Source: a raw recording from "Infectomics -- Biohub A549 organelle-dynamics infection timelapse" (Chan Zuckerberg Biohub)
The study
Live human A549 lung adenocarcinoma cells carrying a fluorescent organelle reporter and a viral-infection sensor are imaged in 3D over time on the Mantis label-free and light-sheet microscope, with or without virus. For this marker, nine fields were filmed with Zika virus (MOI 5, well B1) and nine in uninfected controls (well A1).

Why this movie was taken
It is one of many fields in a systematic collection on organelle dynamics during infection, not chosen for what it shows. Top panel: fluorescence, green = SEC61B (endoplasmic reticulum), magenta = mCherry infection sensor. From general knowledge, not the record, such sensors are anchored in the endoplasmic reticulum and move into the nucleus once cut by the viral protease. Bottom panel: label-free phase of the same field, one plane. 55 frames, 30 min apart, from 3 h to 30 h after infection (taking the archive's time as the first frame); 0.186 µm per pixel. Fluorescence is a projection that may not span the whole cell depth, shown with gamma 0.7 and fixed contrast; the brightest parts can saturate. Bleaching, drift and focus are uncorrected. Fields of one well can overlap.

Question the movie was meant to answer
Do the sensor's location, the endoplasmic reticulum signal and the cells' shape and number change over the hours after Zika virus is added, and if so, when and in which cells?

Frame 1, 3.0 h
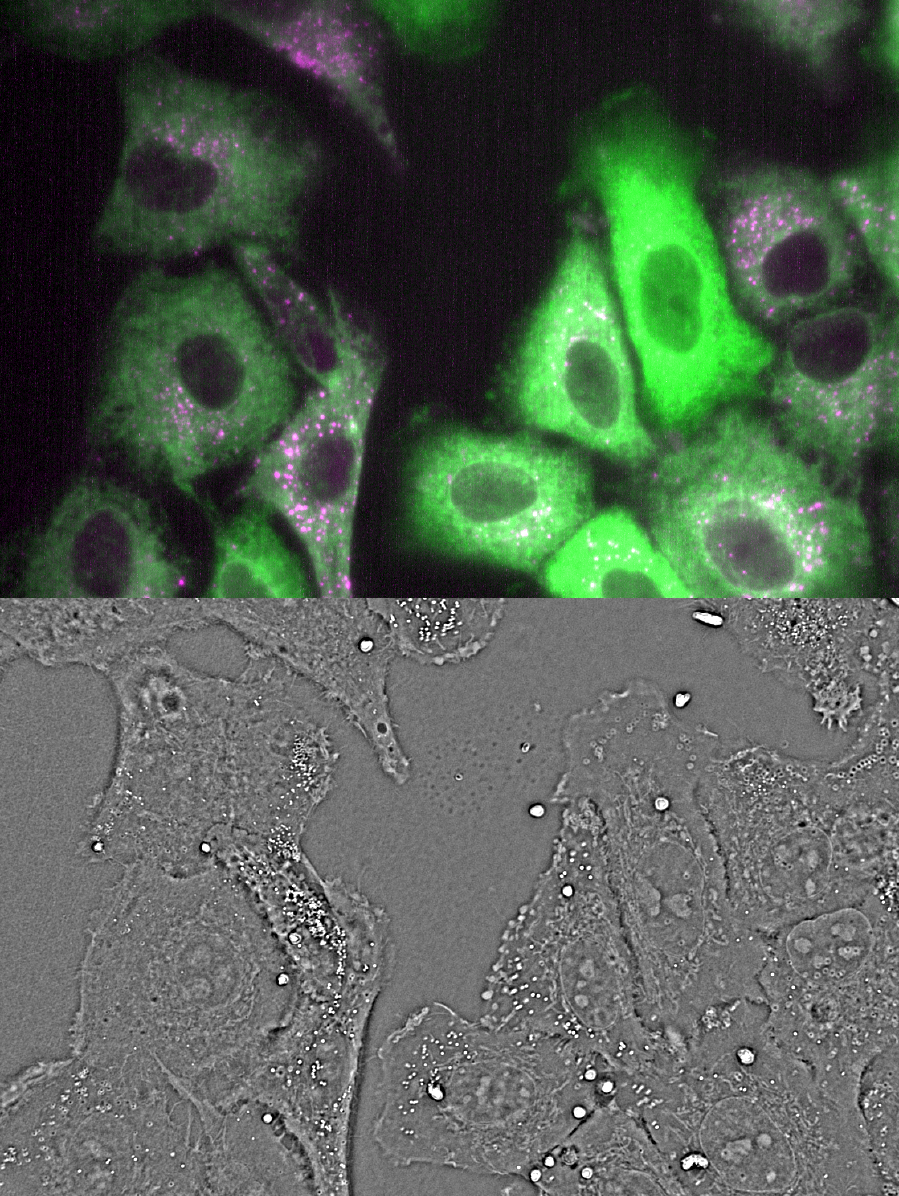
These A549 lung epithelial cells are about to show whether Zika virus takes over their endoplasmic reticulum (ER). SEC61B belongs to the translocon, the channel through which ribosomes feed new secretory and membrane proteins into the ER, so its reporter maps that membrane. From other work, Zika enters by endocytosis, translates its genome as one polyprotein at the ER, and folds ER membrane into replication compartments, often beside the nucleus. Its NS2B-NS3 protease works on the ER's cytosolic face, where it should also cut the sensor and free mCherry to enter the nucleus.

At 3 h, no cell shows clear sensor activation: nuclei are darker than cytoplasm, and mCherry sits mostly in perinuclear puncta. Those puncta are probably sensor in lysosomes, where mCherry resists digestion, or aggregates, rather than viral structures. SEC61B fills the cytoplasm around each nucleus without an obvious compact mass, but its level differs greatly between neighbours, most likely from uneven reporter expression; haze over the brightest nuclei is probably out-of-focus ER. In phase, the cells are mostly flat and spread in loose patches, with intact nuclear outlines and nucleoli; one narrow cell is packed with granules. At MOI 5 most cells have probably met virus, but infection is not yet visible.

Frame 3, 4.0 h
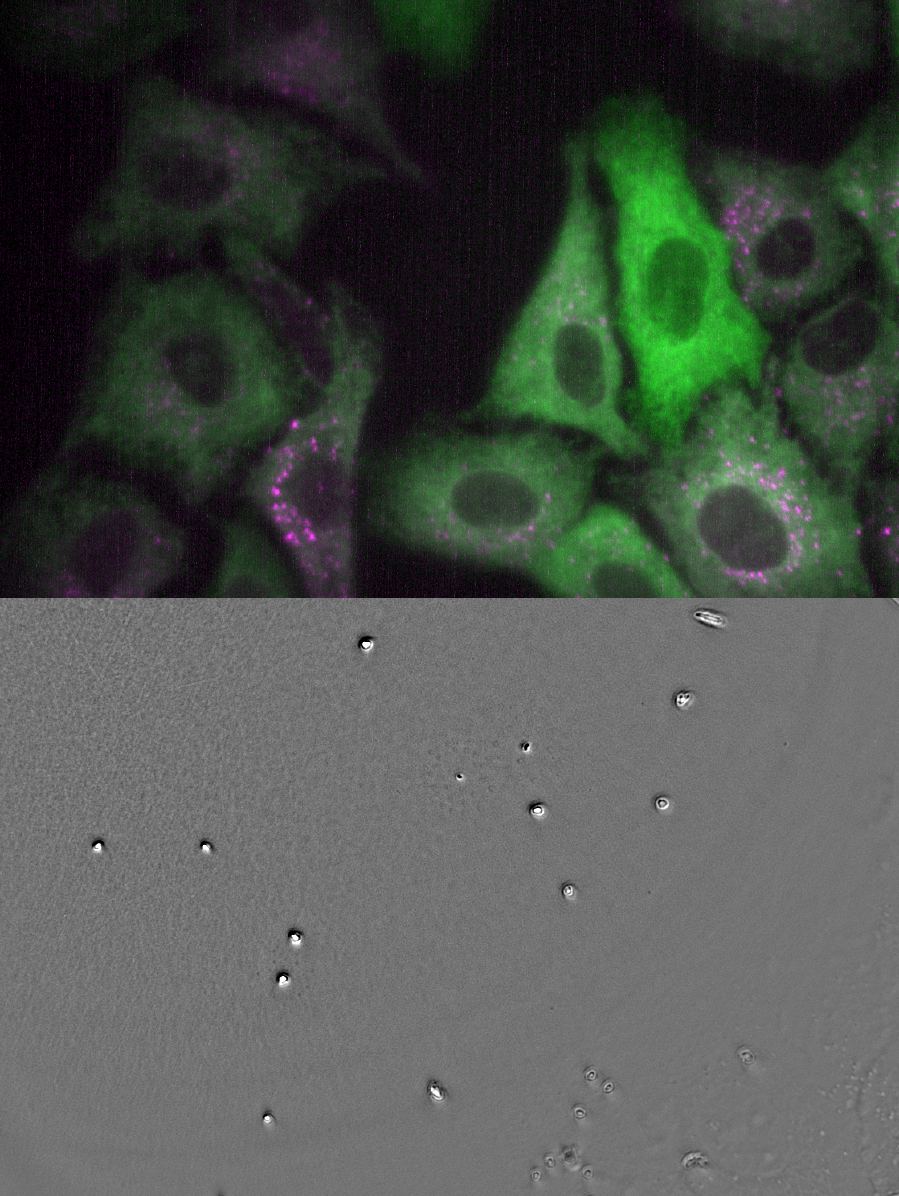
The cells are still crawling and moving organelles about, with no sign yet that viral protease has cut the sensor. Nuclei remain darker than the surrounding cytoplasm in every cell where both can be seen, and mCherry stays in puncta. This fits an early stage, when incoming genomes would be making their first polyprotein, but it cannot tell an infected cell from an uninfected one.

The triangular cell beside the brightest SEC61B cell draws out a narrow tip along its neighbour, and the upper-left cell extends a protrusion into open space, as motile A549 cells do. In the large cell below them, mCherry puncta regroup into an arc hugging the nucleus, probably lysosomes carried along microtubules, although a different focal depth may contribute.

The fall in SEC61B and mCherry at 4 h is not ER loss: cell detail vanishes from phase at the same moment, pointing to a focus shift, while the cells themselves remain present in fluorescence.

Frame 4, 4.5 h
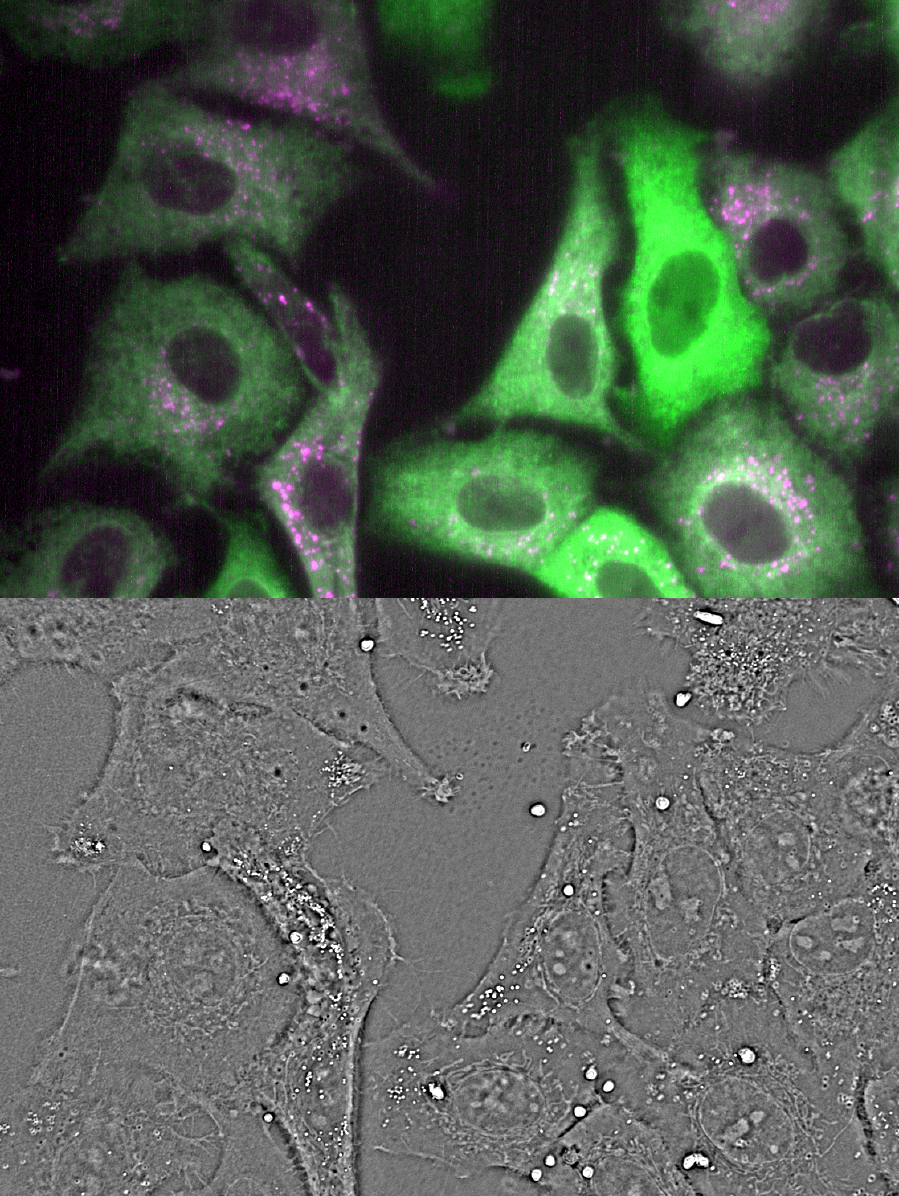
The ER network is intact and the cells remain healthy: with focus back, SEC61B returns in all cells together, confirming that the dip at 4 h was optical and not ER loss or a burst of new synthesis. SEC61B still spreads through the cytoplasm without a compact mass beside any nucleus. Phase again shows smooth nuclear outlines, nucleoli and threadlike perinuclear organelles, probably mitochondria.

The sensor still gives no clear report of protease activity. Nuclei stay darker than cytoplasm, and the faint mCherry haze in several was already present, so it is probably out-of-focus signal. At this stage viral protein is probably too scarce for detectable cutting, though uninfected cells would look the same.

Cell movement continues. The triangular cell draws away from the middle of its bright neighbour, widening the gap between them, while its lower corner reaches outward and its rear attachment thins. The upper, mCherry-rich cell reaching in from the edge of the field, not the upper-left cell beneath it, sends a long process over open substrate; its ruffled tip suggests active actin there.

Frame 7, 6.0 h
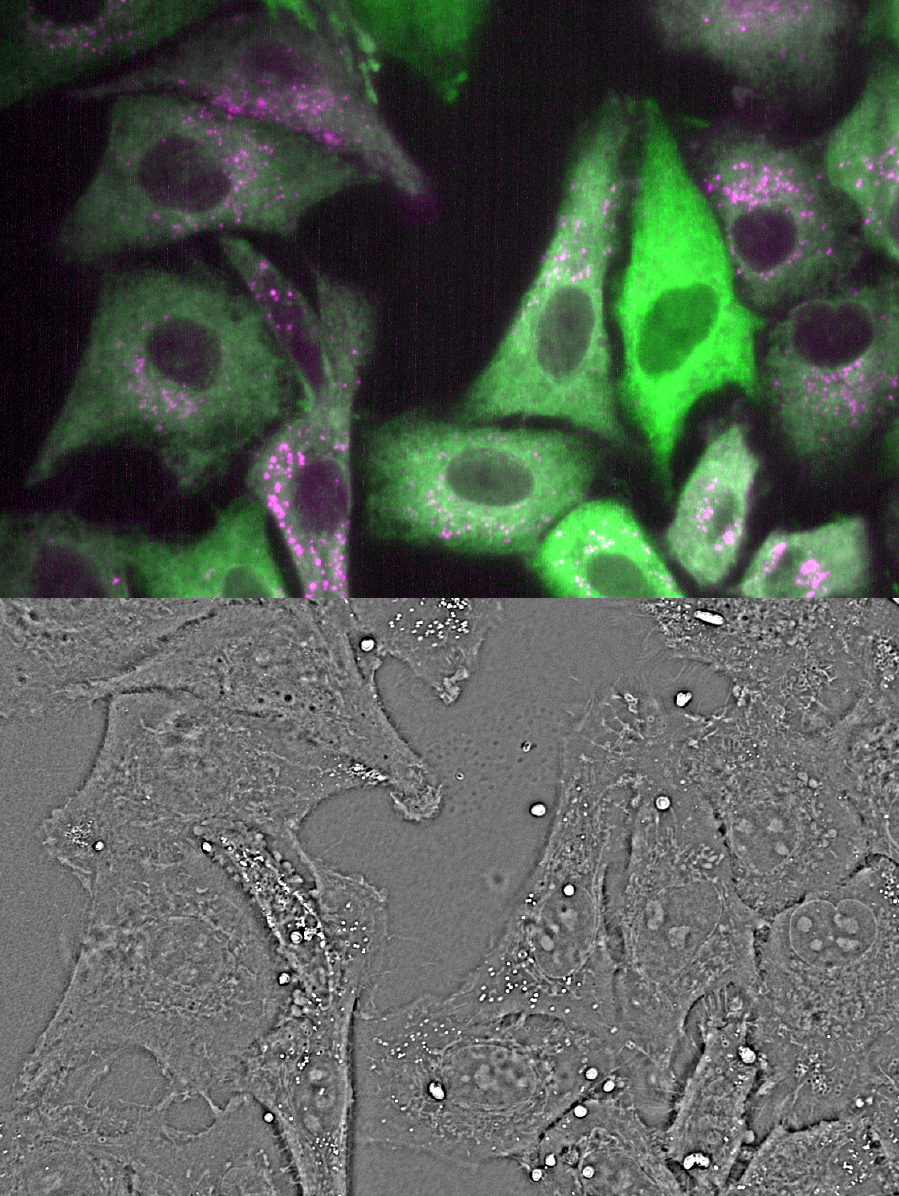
The large cell with the perinuclear arc of mCherry puncta divides, showing that the cell cycle still runs about 6 h after virus was added. Still spread with an intact nucleus at 5 h, it has rounded up by 5.5 h, leaving radiating retraction fibres that keep it tethered to the substrate. Its smooth nuclear outline is gone, and SEC61B surrounds an irregular dark centre, consistent with ER excluded from the chromosomes and spindle after nuclear envelope breakdown. By 6 h two smaller daughters lie apart, each inheriting ER and mCherry puncta. The brighter SEC61B in the rounded cell probably reflects greater thickness, not new ER.

The sensor still shows no clear activation: other nuclei remain darker than their cytoplasm. The daughters' nuclei are hard to read, and mitotic mixing could itself leave some mCherry there, so they are poor early evidence of cleavage.

The triangular cell retracts its thin rear attachment by 6 h, completing the detachment seen earlier.

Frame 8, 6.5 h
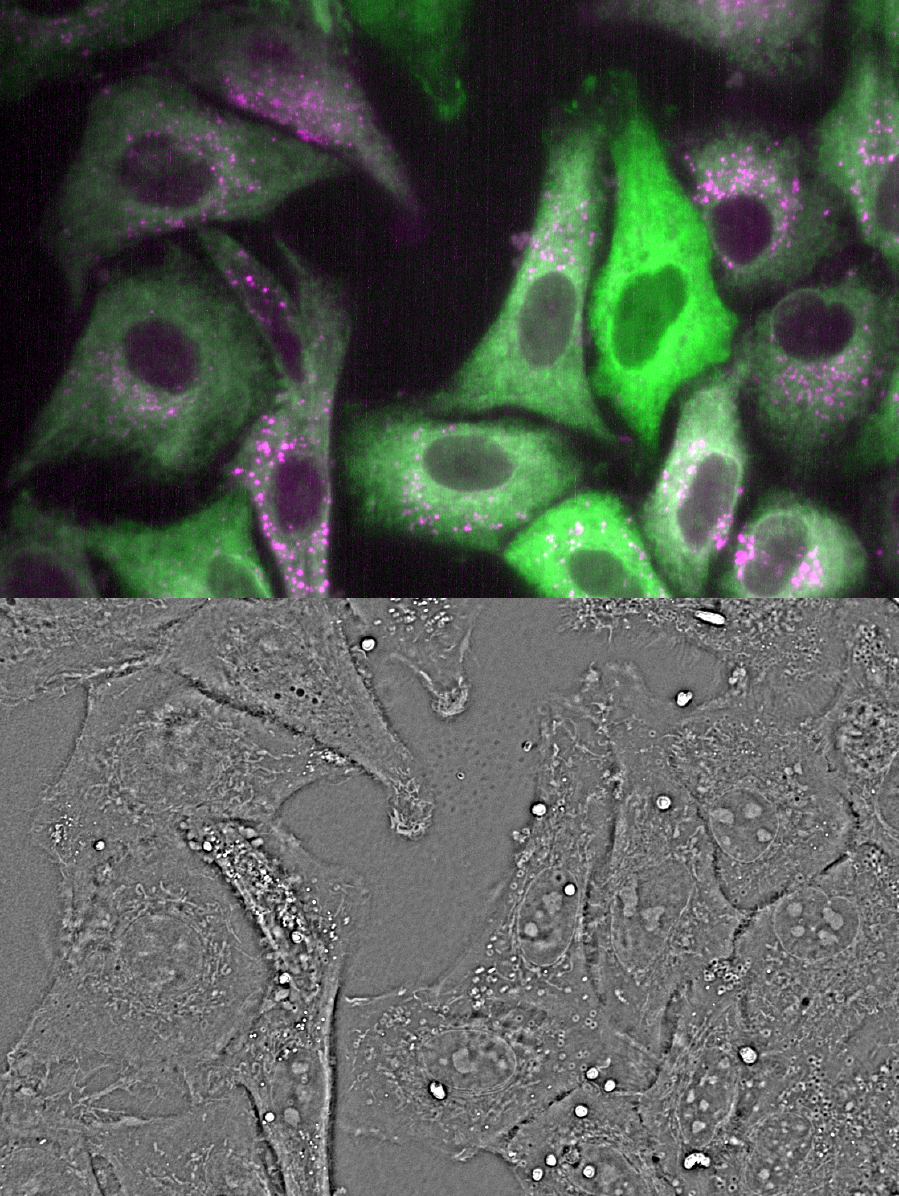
The two daughters are leaving mitosis: each rebuilds an interphase nucleus and flattens back onto the substrate within half an hour of being seen as separate cells. SEC61B now outlines a smooth, enlarged nucleus in each, consistent with ER membrane having wrapped the decondensing chromosomes and joined the new nuclear envelope. Phase shows small nucleoli in the left daughter, suggesting that ribosome production is restarting. As this daughter spreads, it fills the gap beneath its bright SEC61B neighbour and loses its spiky mitotic margin. Its mCherry puncta, and its sister's, cluster beside the nuclei, probably lysosomes gathering around reorganised microtubules.

The sensor still gives no clear protease signal. The daughters' nuclei hold some diffuse mCherry but remain dimmer than their cytoplasm, and material trapped as the envelope closed, or out-of-focus light, could explain it. The other nuclei stay dark, and no compact ER mass has formed. The common displacement of all cells is stage drift, not migration.

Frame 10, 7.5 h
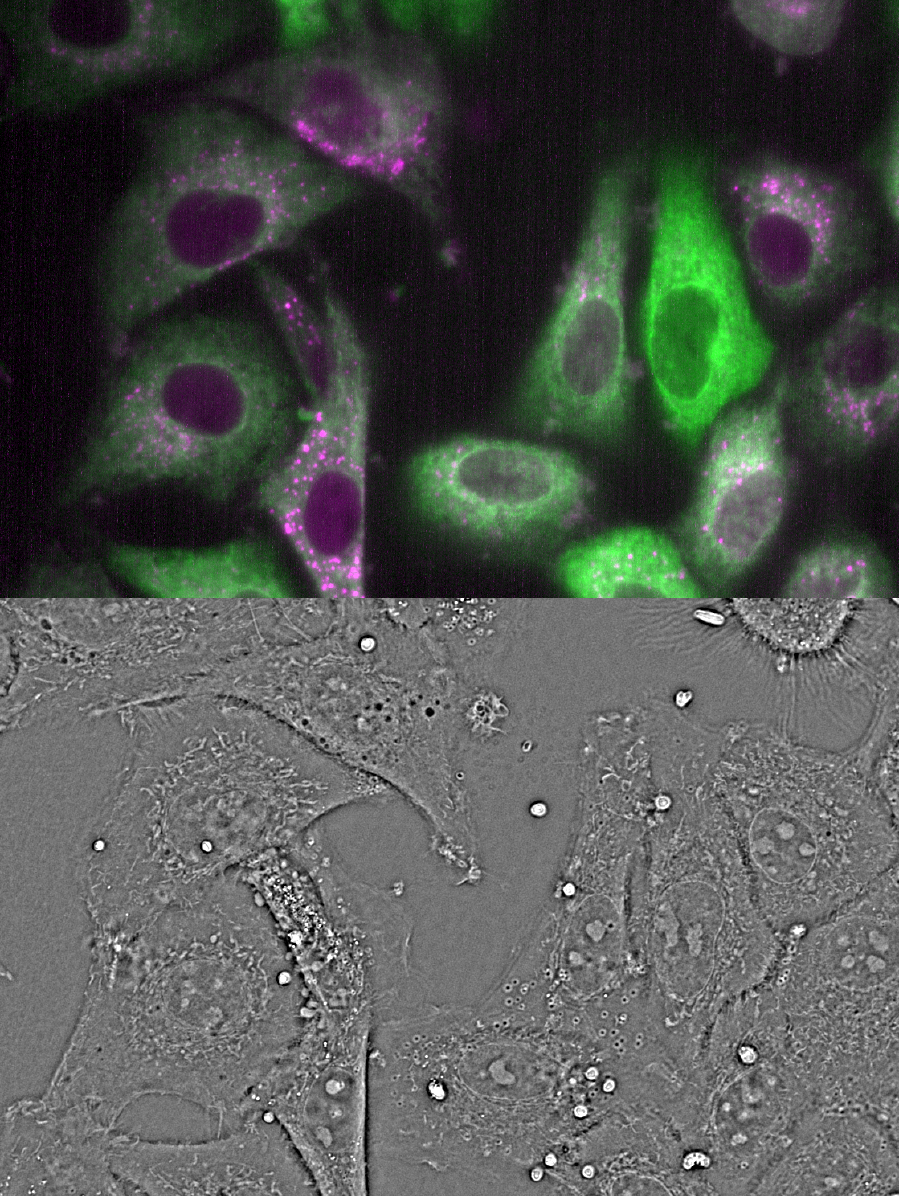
The sensor is probably starting to be cut, cell by cell. The cell to the right of the brightest SEC61B cell changes most: its nucleus goes from about half as bright in mCherry as its cytoplasm at 3 h to three quarters at 6.5 h and roughly equal at 7.5 h. The triangular cell follows closely and the large middle-left cell more weakly; the upper-left cell and the spindle cell beside the granular cell barely change. Both channels dim by 7.5 h, but uninfected fields dim alike and this would not by itself shift the nuclear share. In other work, a dengue reporter of this design entered nuclei from about 8 h (PMC9640912). One near-equal ratio is still weak evidence.

A second cell, at the top right, is probably entering mitosis: flat and spread at 6.5 h, it has rounded up by 7.5 h, with retraction fibres radiating from its base. Nuclear breakdown cannot be confirmed, because the cell lies partly outside the field and out of focus. In the left daughter of the first pair, the nucleus enlarges and mCherry clusters break into scattered puncta, probably as lysosomes redistribute along microtubules.

The bright process near the top retracts by 7.0 h, apparently leaving its ruffled tip behind as a membrane remnant. No compact ER mass has formed.

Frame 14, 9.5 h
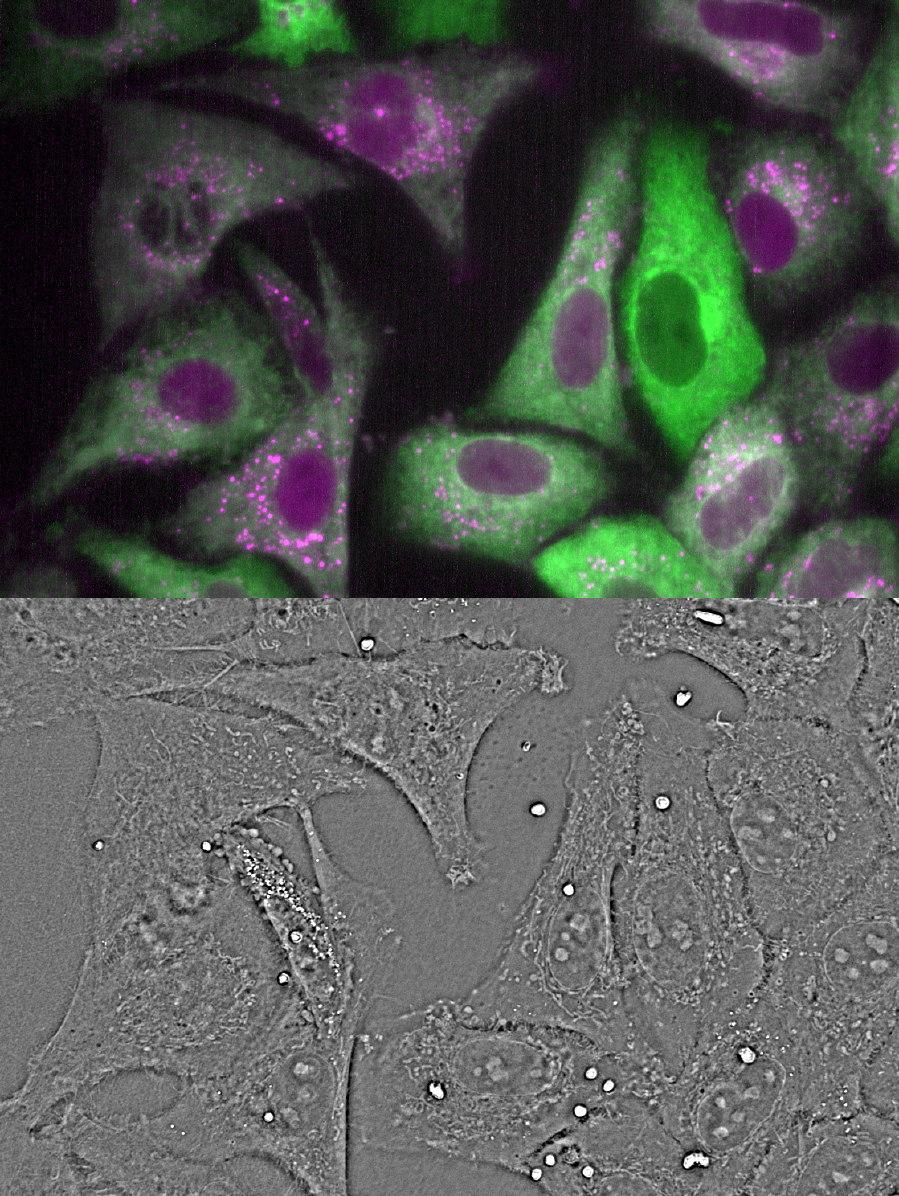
Cleaved sensor is now the best reading in several cells. Nuclear mCherry exceeds the cytoplasm by about half in the cell to the right of the brightest SEC61B cell, and slightly in the triangular and middle-left cells; the upper cell is about level, with much cytoplasmic sensor, and the left daughter of the first division is still below. Uninfected fields at this stage keep nuclei dimmer than cytoplasm under the same imaging, so slow release without virus explains it poorly and NS2B-NS3 activity is likely.

The brightest SEC61B cell gathers ER into a denser patch in a nuclear indentation, clearest at 9.0–9.5 h. This may be an early replication site, though ER crowding around the centrosome or reporter overexpression could look similar. Its nucleus shows little mCherry, but the cell contains little sensor anywhere, so this is not evidence against infection.

The upper-left cell's nucleus becomes irregular from 8.5 h; by 9.5 h SEC61B strands cross it and its diffuse mCherry has faded, suggesting envelope breakdown at mitotic entry or a ruptured, folded nucleus. It has not rounded up. The top-right cell has respread by 8.0 h, with an interphase nucleus visible later, probably after mitosis, although any sister lies unseen.

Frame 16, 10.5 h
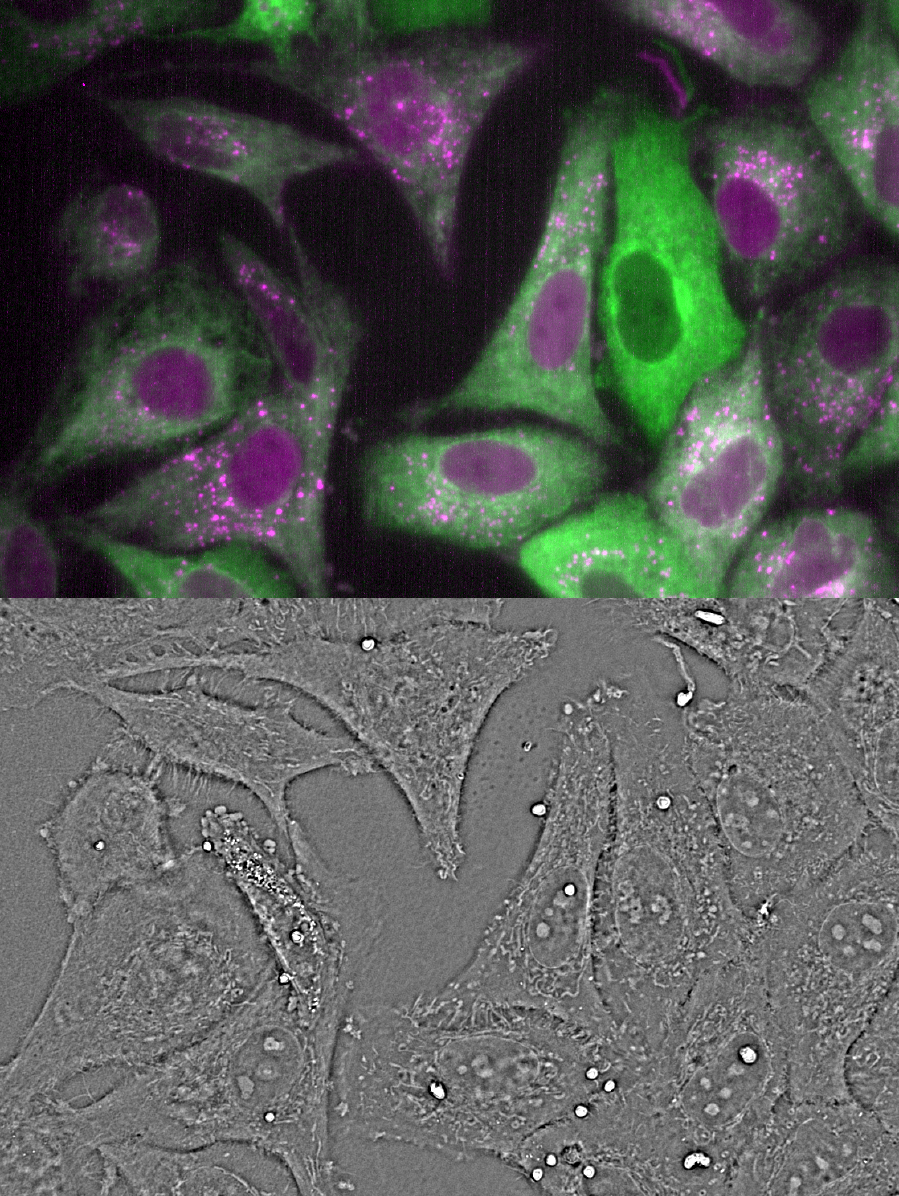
The upper-left cell completes division, resolving the earlier question: its distorted nucleus preceded mitosis. Still spread at 9.5 h, it is round by 10.0 h, with dense retraction fibres tethering it and SEC61B around an irregular dark centre. By 10.5 h two daughters occupy its former territory. The upper one has already spread into a spindle, probably guided by adhesions and fibres its mother left behind, with ER and mCherry puncta around a re-forming nucleus; its sister remains compact. The nuclear distortion began about 1.5 h before rounding, early for ordinary envelope breakdown, so a folded nucleus may have come first.

Freed sensor is spreading to more cells. mCherry in the nucleus now exceeds the cytoplasm by a quarter to a third in the middle-left, spindle, triangular and right-hand cells, whereas uninfected nuclei of the same age still lie below their cytoplasm. This makes viral cleavage the likely cause. The upper cell's nuclear boundary blurs by 10.5 h, perhaps from focus or approaching mitosis. The brightest cell keeps its juxtanuclear ER patch, and the cell below it and to the right also has dense ER beside its nucleus. Their persistence suggests real local ER organisation, whether viral or centrosomal.

